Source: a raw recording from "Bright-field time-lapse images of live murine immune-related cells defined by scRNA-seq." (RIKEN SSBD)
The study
The depositors filmed single live mouse cells, then isolated each with an automated cell picker and assigned its type by single-cell RNA sequencing. One set covers three cell lines (T cell, leukemia, hematopoietic progenitor); the other covers primary CD4+ T, CD8+ T and B cells from blood.

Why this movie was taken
It is one of many single-cell recordings in a collection pairing label-free images with sequencing-defined type; it was not chosen for any event and may be uneventful. This cell was typed as the leukemia line; the three lines were apparently imaged as a mixture (inferred from the file name). No treatment or stimulus is recorded; medium, temperature and substrate are unknown. Greyscale transmitted light, Nikon Ti2-E, 20x objective, one focal plane; brightness is optical contrast and depends on focus, not a reporter. 30 frames, 1 min apart, 0 to 29 min. The field is 32 x 32 µm, enlarged 4x from 100 x 100 px (0.08 µm per pixel as shown), with fixed contrast and no averaging. The crop appears re-centred on the cell in each frame, so travel across the dish cannot be read. Any other cell in view is of unknown type.

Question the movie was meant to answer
No specific question is recorded; what do the cell's shape, outline and internal texture look like over 29 min, and do they change?

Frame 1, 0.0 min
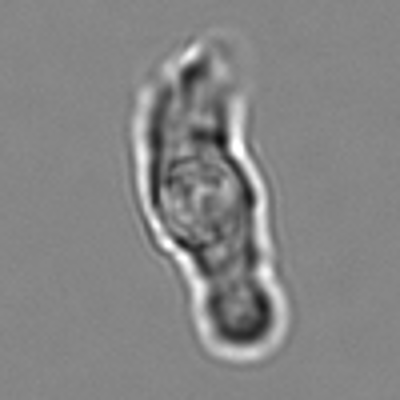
This is a single mouse leukemia cell, unstained, so the contrast comes from how its membrane, nucleus and organelles refract light. In blood-lineage cells generally, actin polymerization pushes out a thin leading edge, while myosin II contracts the cortex and gathers the rear into a compact uropod. Cortical tension otherwise pulls a suspended cell toward a sphere, so holding a long shape usually takes an organized cytoskeleton and often some grip on the substrate. With no stimulus recorded, the movie probes the cell's spontaneous behaviour over 29 min: whether it keeps, reverses or loses any polarity.

The cell is already strongly elongated, about 25 µm long and less than 10 µm wide, with its two ends built differently. A rounded, mottled body about 7 µm across fills the middle and is most likely the nucleus, its texture reflecting chromatin and nucleoli. One end is ragged and borders a very faint fringe, probably a thin lamellipodium. The other narrows to a neck and swells into a smooth, thick knob with a strong bright rim, which fits a uropod, though a large bleb is possible. I therefore guess the cell is migrating with the fringe leading, but one frame cannot show direction.

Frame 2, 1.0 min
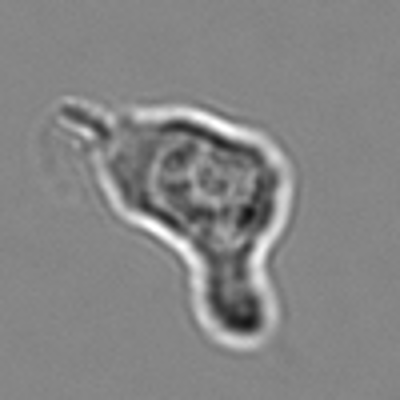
The cell has turned and moved off within a minute while keeping its polarity. Against the faint fixed background it advanced about 11 µm, in a direction between its old front and its new one, which points roughly 60° away; the knob followed from the same end. Provided the stage held still, this shows that the fringed end leads and the knob trails. The bend between front and rear argues against the whole cell simply rotating. Actin assembly has probably shifted to one side of the front, steering the cell while its rear follows. The faint fringe has moved with the front and now flanks a rod about 4 µm long, perhaps a ruffle or fold in the thin lamella, or a stiff actin-rich finger.

The cell body has become shorter and broader, with the mottled nuclear region filling most of it. The knob persists on a clearer neck and is slightly narrower, which, together with its trailing position, favours a contractile uropod over a short-lived bleb, although a minute is too brief to exclude one.

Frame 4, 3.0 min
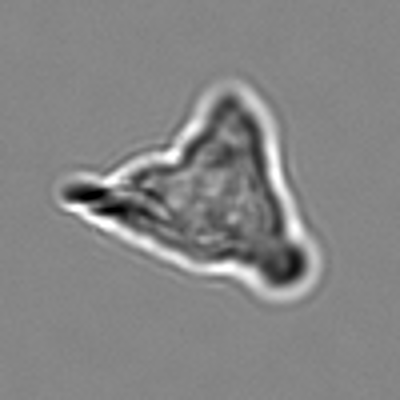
The cell is remodelling its front and drawing in its rear, so it now has three corners rather than a simple front-to-rear axis. It nearly stalled in the first minute, moving about 2 µm, while the rod and faint fringe gave way to a broad, rounded lobe. In the second minute it moved about 8 µm as the lobe narrowed into a pointed tip with dark streaks running back into the body. These are probably folds in a gathering lamella, so the rod was more likely a short-lived ruffle than a lasting finger.

A second corner appeared beside the lobe and grew into a blunt, thick arm, perhaps because actin assembly split between two competing sites, though cortical tension reshaping the body could also contribute.

The knob kept its neck at first, then the neck was largely taken into the body, leaving a smaller knob. During that minute the knob's end advanced about 10 µm while the body's centre moved about 6 µm, so the rear really caught up, as expected of myosin-driven uropod retraction; tilting could exaggerate the shortening. The knob's persistence argues further against a transient bleb. The nuclear outline is less distinct, through deformation or a focus shift.

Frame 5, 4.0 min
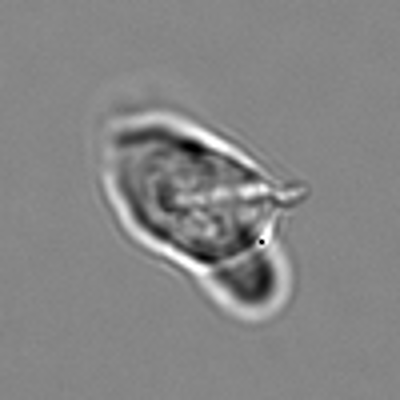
The cell has resolved its three-cornered shape by moving about 13 µm within a minute, along the direction in which its blunt arm pointed. The cell now lies almost wholly beyond its previous outline, with its rear near the spot the arm's end occupied. The arm therefore probably won and became the leading side, while the pointed tip was drawn in. The body is now a compact oval with a faint fringe, probably a new thin lamella, at the end opposite the knob. This fits one actin front replacing two competing sites, while cortical contraction pulled in the rest.

The knob has swollen from roughly 3.5 to 5 µm across as it was carried forward about as far as the body, and it stays smooth, with a thin bright line across its base. Contraction of the body may be driving cytoplasm into a bleb-like rear. The line could be cortex left beneath detached membrane, or simply the edge of a constricted neck.

A bright ridge now crosses the body and extends about 3 µm beyond its edge beside the knob. It is probably a membrane fold continuing into a finger or retraction fibre, though its height in the cell is unknown.

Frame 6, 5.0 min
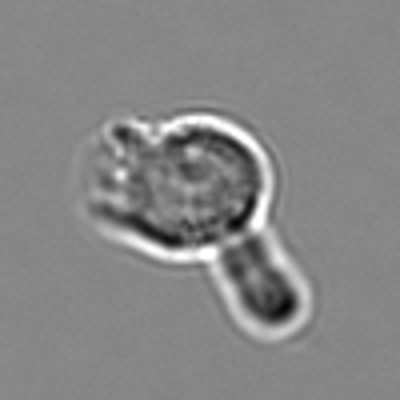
The cell has made a long advance, roughly 20 µm in one minute along its front-to-knob axis, and has sorted itself into three zones: a ridged front, a round body about 10 µm across, and a long rear stalk. The knob has lengthened from about 5 to 8 µm while becoming slightly narrower, so it has been drawn out rather than simply inflated. Its end travelled about 19 µm and the body about 22 µm, so the rear did not stay gripping one spot; the body probably outran a rear that was being towed, and contraction squeezing cytoplasm through the neck may have helped. Mottled contents now fill the stalk, probably organelles, which favours a uropod over a fresh, organelle-poor bleb and weakens my bleb-like reading. Tilting into the focal plane could add to its apparent length. Sharp shoulders still mark its base, consistent with a contractile constriction.

At the leading end, the smooth front has broken into short ridges behind the faint fringe, probably ruffles in a lamella driven by actin assembly. The ridge and finger beside the knob are gone, so they were a transient fold or protrusion.

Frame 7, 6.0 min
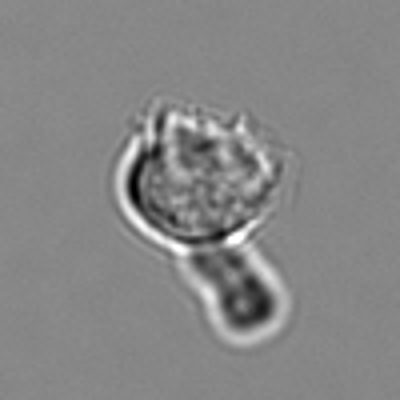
The cell has advanced about 7 µm toward its former front, and its body now covers most of the ground that front occupied. The short ridges and faint fringe no longer stand on that flank, which is rounded behind a smooth, sharp rim. The old front was therefore largely overrun by the advancing body rather than simply pulled back. Short ridges and small spikes now span the side roughly opposite the stalk, with faint fringe at both ends of that arc, so actin assembly has probably spread or shifted along the cortex. The body rolling about its neck could look similar. The rear kept nearly the same direction but moved forward with the cell, so front and rear are again roughly opposite.

The stalk stays about 8 µm long, so it has stopped lengthening, but it now narrows midway before a swollen tip. Its persistence and mottled contents continue to favour a uropod, and the waist may reflect local cortical contraction. A dark curved boundary separates the granular body from the stalk base, probably the nucleus or body cortex lying against the neck.

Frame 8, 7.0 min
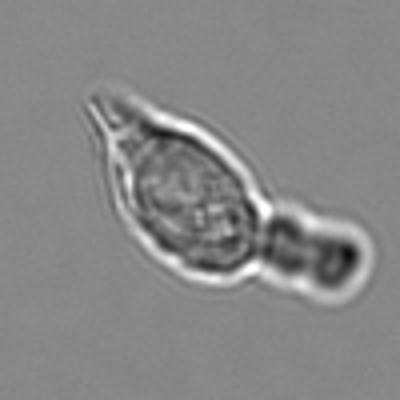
The cell has stretched back into a spindle while advancing about 11–12 µm, and it moved toward the flank that was smooth a minute ago rather than along the middle of its ruffled arc. The broad set of ridges and spikes was thus not the front that set its course. The leading end now tapers to a forked tip with a faint fringe. Actin assembly has probably become confined to a small patch while cortical tension pulled in the flanks, which are now smooth. The body narrowed from about 13 to 10 µm, and its oval granular core, probably the nucleus, elongated along the new axis. The pointed tip could instead be a fold or a tether left by withdrawing lamella.

The stalk swung roughly 50° as the cell's long axis turned in the same sense, and its end moved about 9 µm. A rear firmly gripping along its length would not allow that; it is being towed, with at most a weak attachment. The stalk remains about 8–9 µm long, and its persisting waist now divides two dark segments, consistent with local cortical constriction of a lasting uropod.

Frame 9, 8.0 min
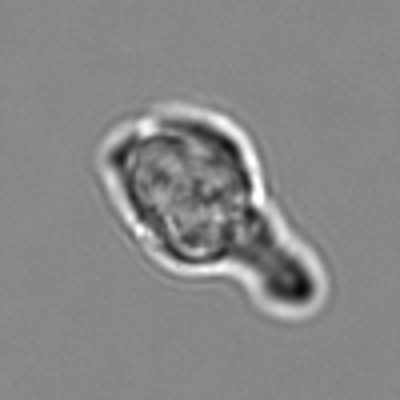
The cell is rounding up while still advancing: it moved about 10 µm, and its body has flowed over the place where its forked tip stood. Its rear advanced about 9 µm along the axis and its leading edge only about 5 µm, so the cell shortened from about 27 to 22 µm mainly because the back caught up. The front is now a blunt corner with a smooth, thick rim and two small bright spots, perhaps folds of gathered membrane. Protrusion probably slowed relative to contraction at the rear and body, but it did not stop. The granular core, probably the nucleus, has rounded with the cell, as expected if tension had been stretching it.

The sharp constriction at the stalk's base has largely opened. The dark boundary there has broken up, small granules now lie across it, and the near segment widens into the body, leaving the swollen tip distinct. Local contraction may have relaxed, though tilt or refocusing could make the base look open. The stalk swung back by roughly 30° as it was carried forward, and it still marks the rear.

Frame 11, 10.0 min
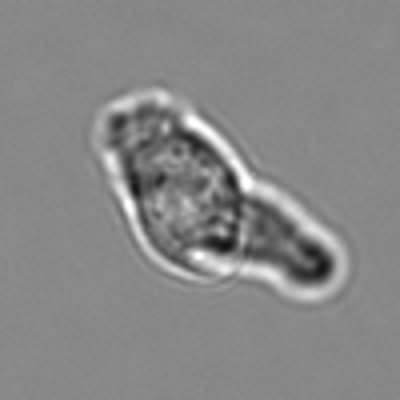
The cell has kept travelling, by about 9 and then 7 µm, and has rebuilt its front and the neck between body and stalk. In the first minute its leading edge ran about 11 µm forward, ending in a smooth, faint lamella about 5 µm wide opposite the stalk with ridges behind it, probably new actin assembly with folded membrane. By 10 min a thicker, granular lobe stood ahead and the cell covered the ground the sheet had occupied, so cytoplasm probably flowed into and past the sheet rather than the sheet simply retracting. The body meanwhile lengthened into an oval.

At the rear, sharp shoulders and a curved boundary returned by 9 min and the stalk stayed about 9 µm long, so the open base seen at 8 min did not last; tilt or refocusing may have contributed to it. The stalk then swung roughly 25°, bending the cell, and its waist softened, suggesting local constriction relaxed. Its bright edge now runs into the body's outline inside a faint outer arc, so stalk and body probably overlap at different heights.

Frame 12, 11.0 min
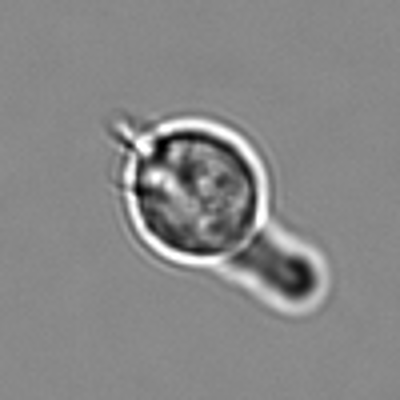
The cell has drawn itself into an almost perfect sphere with a rear stalk, more completely than at 8 min, without stopping. It advanced about 6 µm in this minute, and the sphere sits on the place where the granular lobe stood. Body contents therefore probably flowed forward into the lobe while the rear drew up about 7 µm, rather than the front pulling back. The circle is about 11 µm across with a smooth, continuous rim, as expected if cortical tension briefly outweighs spreading. A finger about 4 µm long and bright folds just inside the rim mark the leading side, probably gathered membrane, or a retraction fibre.

The stalk shortened slightly, to roughly 7–8 µm, and kept nearly the same direction, so rounding has not absorbed it. A thin arc completes the body's circle across its base, which fits a tight cortical ring or the body's edge overlapping a stalk at another height. That sharp division leaves open that the stalk is an attached fragment or small neighbour, although one that has followed the body through every move; I still favour a uropod.

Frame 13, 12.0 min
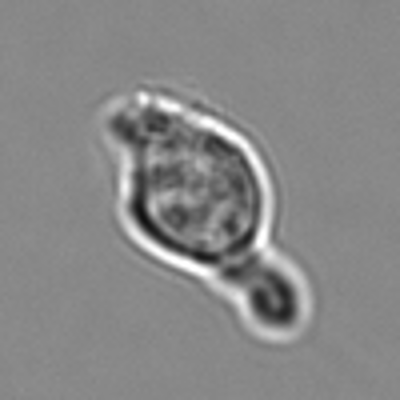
The cell has run forward about 16 µm after rounding, led by a new front on nearly the same part of its cortex as before. The sphere has become a teardrop about 13–14 µm long, with a blunt, granular lobe edged by a faint fringe where the finger and folds were. Polarity evidently survived the rounding; actin assembly has probably continued or restarted at that pole, with the folded membrane supplying surface. The finger may have been absorbed into the lobe or simply withdrawn.

The knob advanced about as far as the body, and a very faint thread now runs back from it, probably a retraction fibre; in other migrating cells, long thin fibres are left in the wake [PMC9786993]. The stalk is still about 7–8 µm long but has swung roughly 20°, and its rounded tip is again distinct from the segment near the body, suggesting that the waist has tightened or the stalk has bent. The thin arc across its base is less continuous, and one flank of the body now tapers smoothly into it. This modestly favours a uropod over an attached fragment or neighbour, although refocusing could also alter that boundary.

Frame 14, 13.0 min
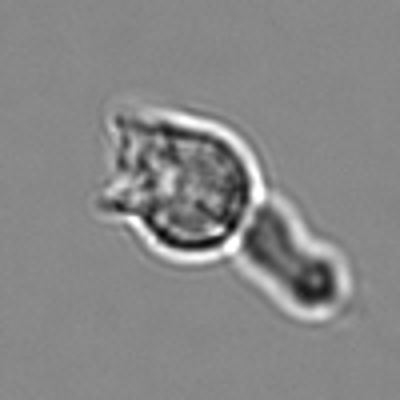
The cell has broadened its front and sharpened the division between body and rear stalk. It slowed to about 4 µm this minute, moving toward its new front. The blunt lobe has become a front about 7 µm wide with two projecting corners, a concave edge between them and short ridges behind. Actin assembly has probably spread along the cortex, with the corners extending or holding on while the edge between them lags and folds.

The flank that tapered into the stalk has been replaced by a sharp-shouldered neck, while the body behind the front has rounded and the stalk has lengthened to about 10 µm. The body's centre moved about 6 µm and the knob's end about 3 µm, so the body probably pulled ahead of a lagging rear; cortical contraction at the neck, or a stalk sliding out from beneath the body, could add to it. The faint thread still trails from the knob along the ground the cell has crossed, consistent with a light tether to the dish. The returned arc across the base undercuts my use of its fading at 12 min as evidence for a uropod, although coordinated reshaping still favours one. Front and stalk turned in the same sense, so some whole-cell rotation is likely.

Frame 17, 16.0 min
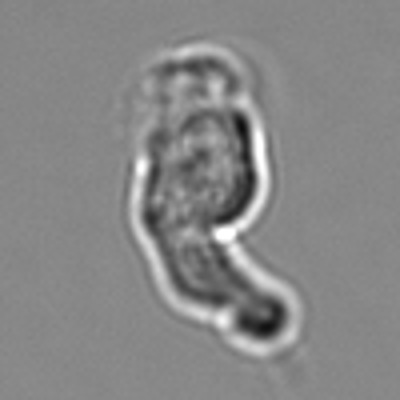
The cell has steered sharply by moving its protrusion to another flank, and its path has followed. The two-cornered front first flattened into a thin, ruffled lamella about 6 µm long as the body bulged to one side and the cell moved about 6 µm. By 15 min the body had advanced another 4 µm over that lamella's ground and tapered roughly 90° away, on the bulging side, with a faint tip and crosswise bands that are probably membrane folds. The cell then travelled about 13 µm toward the new taper, which became a blunt lobe with a faint fringe by 16 min. That travel is the best evidence that actin assembly was redirected there, though the body pivoting about its neck could contribute.

The rear neck opened early, and the body now runs into the stalk along one smooth flank, with a sharp notch opposite and granular texture extending into the stalk. This makes a shared cytoplasm, and so a uropod, more likely than the fragment or neighbour I left open at 11 min, although overlap remains possible. The waist before the stalk's knob persists, consistent with local cortical contraction, and a short faint thread still trails behind the knob.

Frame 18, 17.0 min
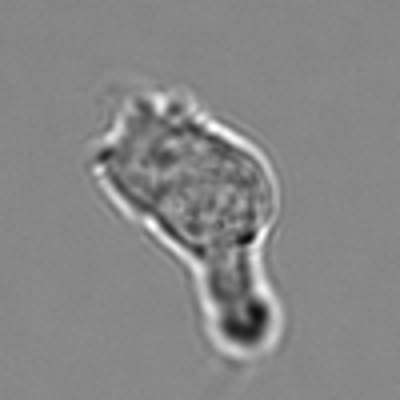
The cell has steered again and reversed its bend, this time without losing the continuity between body and stalk, but its body has not followed the new front. Its front turned roughly 45° toward one side while the stalk swung the opposite way by about 25–30°, so whole-cell rotation cannot explain the change. Actin assembly has probably shifted along the cortex: the rounded lobe has become a broad, uneven edge with short knobs, a sharp corner and a faint fringe beyond, resembling the folded, ruffled front at 13 min. Yet the body moved about 6 µm sideways, away from that edge, and the leading end drew back about 3 µm along the old axis, so forward migration has stalled for this minute.

The deep notch between body and stalk has opened into a shallow shoulder, leaving a neck about 5 µm wide with grey contents running through it and no complete arc across it. This again favours a uropod. The stalk has straightened and shortened from about 12 to 9 µm, and its waist has softened, while the knob's end moved only about 3 µm; probably the base was drawn into the body as cortical contraction redistributed. The nuclear outline has blurred into finer granularity, probably partly because focus changed.

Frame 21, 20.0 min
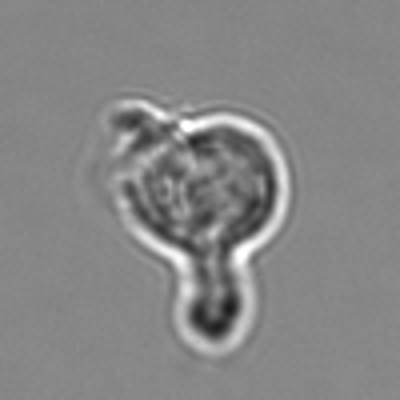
The cell has run through withdrawal, a fast dash and a stall, with a different front in each minute. By 18 min it had dropped its uneven front, whose edge fell back about 5 µm as the body backed up about 3 µm toward the nearly stationary knob; this is a real collapse. A smooth, triangular sheet about 6 µm long stood out from a neighbouring flank. The sheet lacks granules, as expected if an actin meshwork excludes organelles, and its pointed shape favours a lamella over a rounded bleb. The bright line at its base probably marks the step up to the thick body.

By 19 min the sheet had gone and the cell had jumped about 16 µm in a direction well away from it, so the sheet did not lead. The body had rounded to about 11 µm, with strong folds inside its rim, probably surface gathered as cortical tension prevailed. By 20 min a folded lobe and faint fringe had emerged near the 17 min front, but the cell had moved less than 1 µm, so protrusion alone did not carry it.

The stalk persists at about 7–8 µm. The arc across its base returned with rounding, then gave way to a continuous grey channel, so it probably reflects cortical constriction or the body lifting out of the stalk's plane; this again favours a uropod.

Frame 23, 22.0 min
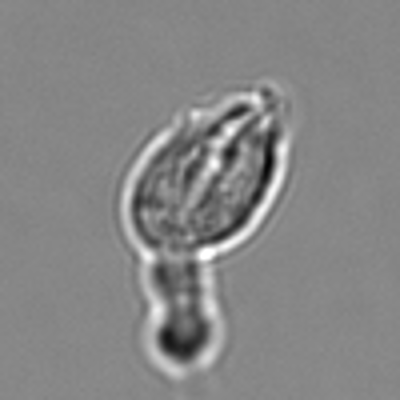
The cell has re-aimed its front across the body axis but has gone forward and then back, ending close to where it started. In the first minute the folded lobe was withdrawn, the body tapered to a narrow, granular tip roughly 65° away, and the cell advanced about 5 µm. In the next it backed up about 5 µm, knob included, while the body leaned about 20° further and the tip became blunter with a faint fringe. Actin assembly has probably shifted to the new site while cortical tension drew in the old one, though the body rolling about its neck could contribute. The backward step could be elastic recoil of a tethered rear: short, faint threads stand just behind the knob. This is a guess.

A bright ridge with dark borders has grown from a short streak to about 9 µm, running from the tip back over the body. It is probably a surface fold, aligned as the cell stretches, although a groove in the nucleus could look similar.

The stalk lengthened from about 7–8 to 9 µm and regained its waist as the knob moved back slightly further than the body; renewed local constriction may contribute. The arc at its base sharpened at 21 min, while the body was tapered, then partly broke up; body rounding is therefore not required for it, contrary to the link I drew at 20 min.

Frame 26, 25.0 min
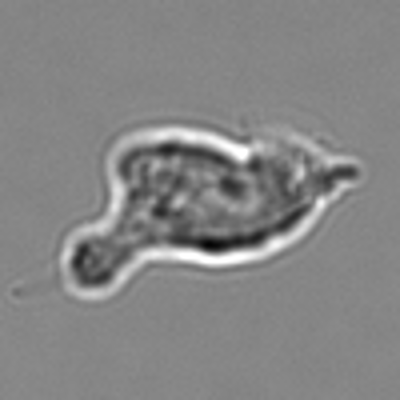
The cell has pivoted about its rear, broken into a fast run and stretched again, trailing a clear thread about 4 µm long behind its rear knob. By 23 min the body had swung about 11 µm while the knob's end moved only about 1 µm, as if the rear were held. A folded lobe with a faint fringe then stood ahead of a round, well-outlined core, probably the nucleus. A minute later the cell had run about 19 µm in the lobe's direction, its knob arriving where the lobe had been, and the body had rounded to about 13 µm; a thread trails from the knob. It is probably a retraction fibre, so the rear may have let go of a small attachment, although a free filament would look similar.

By 25 min the cell had moved about 6 µm further and stretched again, ending in a finger about 3 µm long beside a faint lamella, probably as actin assembly restarted. Front and stalk ended up turned roughly 45–50° in the same sense, which the pivot about the knob largely explains.

The stalk briefly turned pale with a thin dark outline while the body kept its bright rim, so they probably lie at different heights and a focus or tilt change contributed. The stalk now measures about 5–6 µm, with granules running through an open neck, consistent with its base merging into the body.

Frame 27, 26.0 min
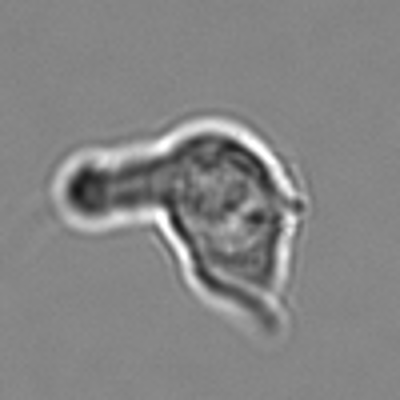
The cell has re-aimed its front again and its rear is once more a long stalk. The front now tapers about 75° from its earlier direction, while the stalk swung only about 35° in the same sense. Whole-cell rotation may therefore explain part of the turn, but the cell also bent, probably as actin assembly moved to a new flank. The cell as a whole moved only about 4 µm, toward the new side, and its old leading edge drew back about 2 µm. A short stub with a trace of fringe on the other flank is probably what remains of the earlier finger and lamella. The new front carries a smooth rod about 7 µm long that projects roughly 3 µm past the body. Its blurred tip suggests a fold or finger lifting out of focus.

The stalk lengthened from about 5–6 to 8 µm with granular contents still continuous through its neck, so any merging of its base at 25 min was brief or partly a tilt effect. The knob's end moved about 7 µm, so it is not firmly anchored. The trailing thread is fainter but still present, running back over ground the cell has crossed, which suits a slack or peeling retraction fibre.

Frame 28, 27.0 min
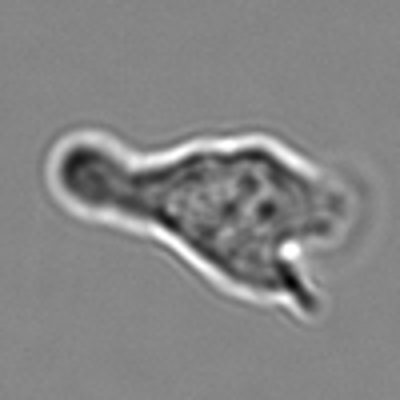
The cell has returned its front to the flank it left a minute ago and straightened into a spindle about 24 µm long, advancing about 5–6 µm that way. A blunt lobe with small granules, bordered by a faint fringe 2–3 µm wide, now protrudes on the side where only a short stub stood. Actin assembly has probably strengthened there, so my reading of the stub as merely a leftover was incomplete: it marked a site that was still active or could be reactivated. The front turned roughly 60° while the stalk swung about 20° the opposite way, which excludes whole-cell rotation as the main cause.

The rod outlasted the front it belonged to, but shortened from about 7 to 4–5 µm and now sits beside the lobe as a sharp, dark spike, probably a fold or finger being drawn in. A bright spot in the notch between them may be pinched membrane focusing light.

The body now tapers into the stalk through a neck about 3–4 µm wide with continuous grey contents, again favouring a uropod. The trailing thread is no longer visible.

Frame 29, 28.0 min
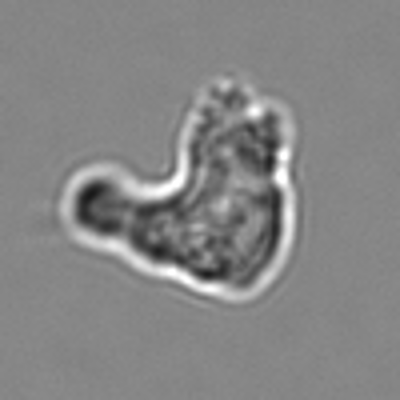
The cell has moved its front to another flank and bent into an L, turning the front roughly 90° while the rear knob swung only about 10°. That mismatch rules out whole-cell rotation as the main cause. The blunt lobe and fringe no longer stand out, but a smooth, rounded body edge has filled almost all the ground the lobe held. The leading edge there neither advanced nor fell back, so the lobe was filled in rather than withdrawn, while the fringe and spike were lost. Actin assembly has probably shifted to the side.

The new front is a thick lobe about 8–9 µm long and nearly as wide, filled with dark granules almost to its tip. Cytoplasm has probably flowed in behind the protrusion, although folds in a ruffled surface could also look granular. A notch splits the tip into two unequal bulges, perhaps competing growth sites. Bright spots in the notch and along the outer flank may be pinched membrane.

The stalk shortened from about 8 to 5–6 µm as the knob's end came forward about 7 µm and the body's centre only about 3 µm, so the rear was drawn up toward the body. It still joins the body through a continuous grey neck, again favouring a uropod.

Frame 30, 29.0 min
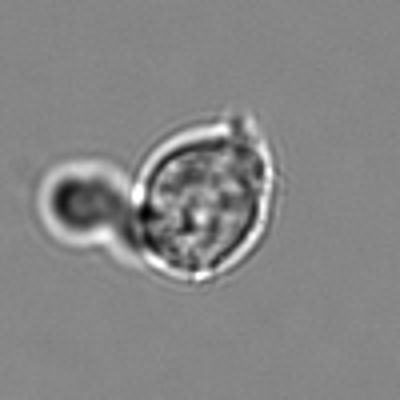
The cell has collapsed its thick front lobe and rounded up while staying in place, moving only about 1 µm. At 8, 11, 19 and 24 min it also rounded, but then it was travelling 6–19 µm in the minute. Within this minute, the 8–9 µm lobe shrank to a stub under 2 µm on the same flank and the L-shaped body became a near-circle 11–13 µm across. Cortical tension has probably overtaken actin assembly there, driving the lobe's granular cytoplasm back into the body. The stub is probably folded remnant membrane, though by 27 min such a stub had preceded a new front.

The stalk lengthened again from about 5–6 to 7–8 µm although its end barely moved, so its base was not permanently absorbed. Its neck has a sharp notch and a partial dark boundary, consistent with renewed constriction. The stalk is now blurred while the body is sharp, so it probably lies at another height and some lengthening may be tilt.

Over 29 min, the cell showed a persistent rear and a wandering front without a recorded stimulus, and ended about 135 µm from its start after a path of about 235 µm. A trailing, sometimes threaded rear makes a uropod likely, though no marker proves it.

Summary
This leukemia cell, with no recorded stimulus, migrated with a lasting rear behind a front that it repeatedly rebuilt and re-aimed. In migrating leukocytes, an actin-rich lamellipodium leads and a uropod trails [PMC2808253]; neither actin nor myosin was labelled here, so their roles are inferred.

The faint fixed background lets each crop be aligned with the next, so travel can be read if the stage held still. The cell ended about 135 µm from its start after a path of about 235 µm, averaging 8 µm per minute (range 0.5 to about 21). It ran almost straight for 15 min (about 129 µm net), with the knob trailing. It turned at 16 min, then alternated stalls (17, 20 min), backward steps of 3–5 µm (18, 22 min), a pivot about the knob (23 min) and fast runs (19, 24 min), before slowing to a stop (25–29 min). The body rounded at 8, 11, 19 and 24 min while advancing 6–19 µm in that minute; the front was usually overrun or the whole cell moved past it. Clear withdrawal without advance occurred at 18 and 29 min. The stalk changed length and its neck narrowed and opened, but it never disappeared, and from 12 min a faint thread was intermittently visible behind it. It most likely is a uropod with a retraction fibre.

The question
The movie answers the descriptive question clearly for outline, but only partly for internal texture. The outline changed almost every minute between a spindle (0, 7, 27 min), a ruffled or lobed body (6, 12, 28 min) and a near-sphere with a stalk (11, 29 min). The stalk was the constant feature.

Internally, a granular core, probably the nucleus, elongated and rounded with the body (7–8 min); folds came and went, including a ridge about 9 µm long at 22 min. Focus and height also alter texture, as the blurred stalk beside a sharp body shows at 29 min. In the same collection, two other leukemia recordings show a persistent rear bulge, trailing thread and changing front; a third shows two joined cells that barely travel. One T-cell recording shows a round, still cell, and one progenitor recording a travelling cell without a comparable stalk. The pattern recurs in this line, but so few cells cannot make it diagnostic.

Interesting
1. Rounding usually coincided with travel rather than a pause (8, 11, 19, 24 min), and some large protrusions did not lead the cell (6, 18, 20 min). Cortical flow or rear contraction may move it as much as the visible front does; in neutrophil-like HL-60 cells, sheet-like pseudopods are dispensable for locomotion in collagen but promote turning [PMC5614560]. I am confident of the movements, not the mechanism. Imaging F-actin and myosin II at seconds per frame, with Arp2/3 or ROCK inhibition, would test it.

2. The stalk kept a knob, and its waist and neck kept returning (6, 12, 22, 29 min). It followed every run and trailed a thread that at 12–14 min lay still along the cell's track. A uropod is likely, but an attached fragment or small neighbour is not excluded. Three-dimensional membrane imaging, photobleaching of a cytoplasmic dye and staining for phospho-ERM and myosin would separate these.

3. From 19 to 23 min the knob ended only about 3 µm from where it began while the body advanced, recoiled and pivoted; a run of about 19 µm followed. A temporary elastic tether at the rear could explain this, but so could loss of front drive. My confidence is low. Interference-reflection or adhesion imaging, or cutting the thread with a laser, would test it.

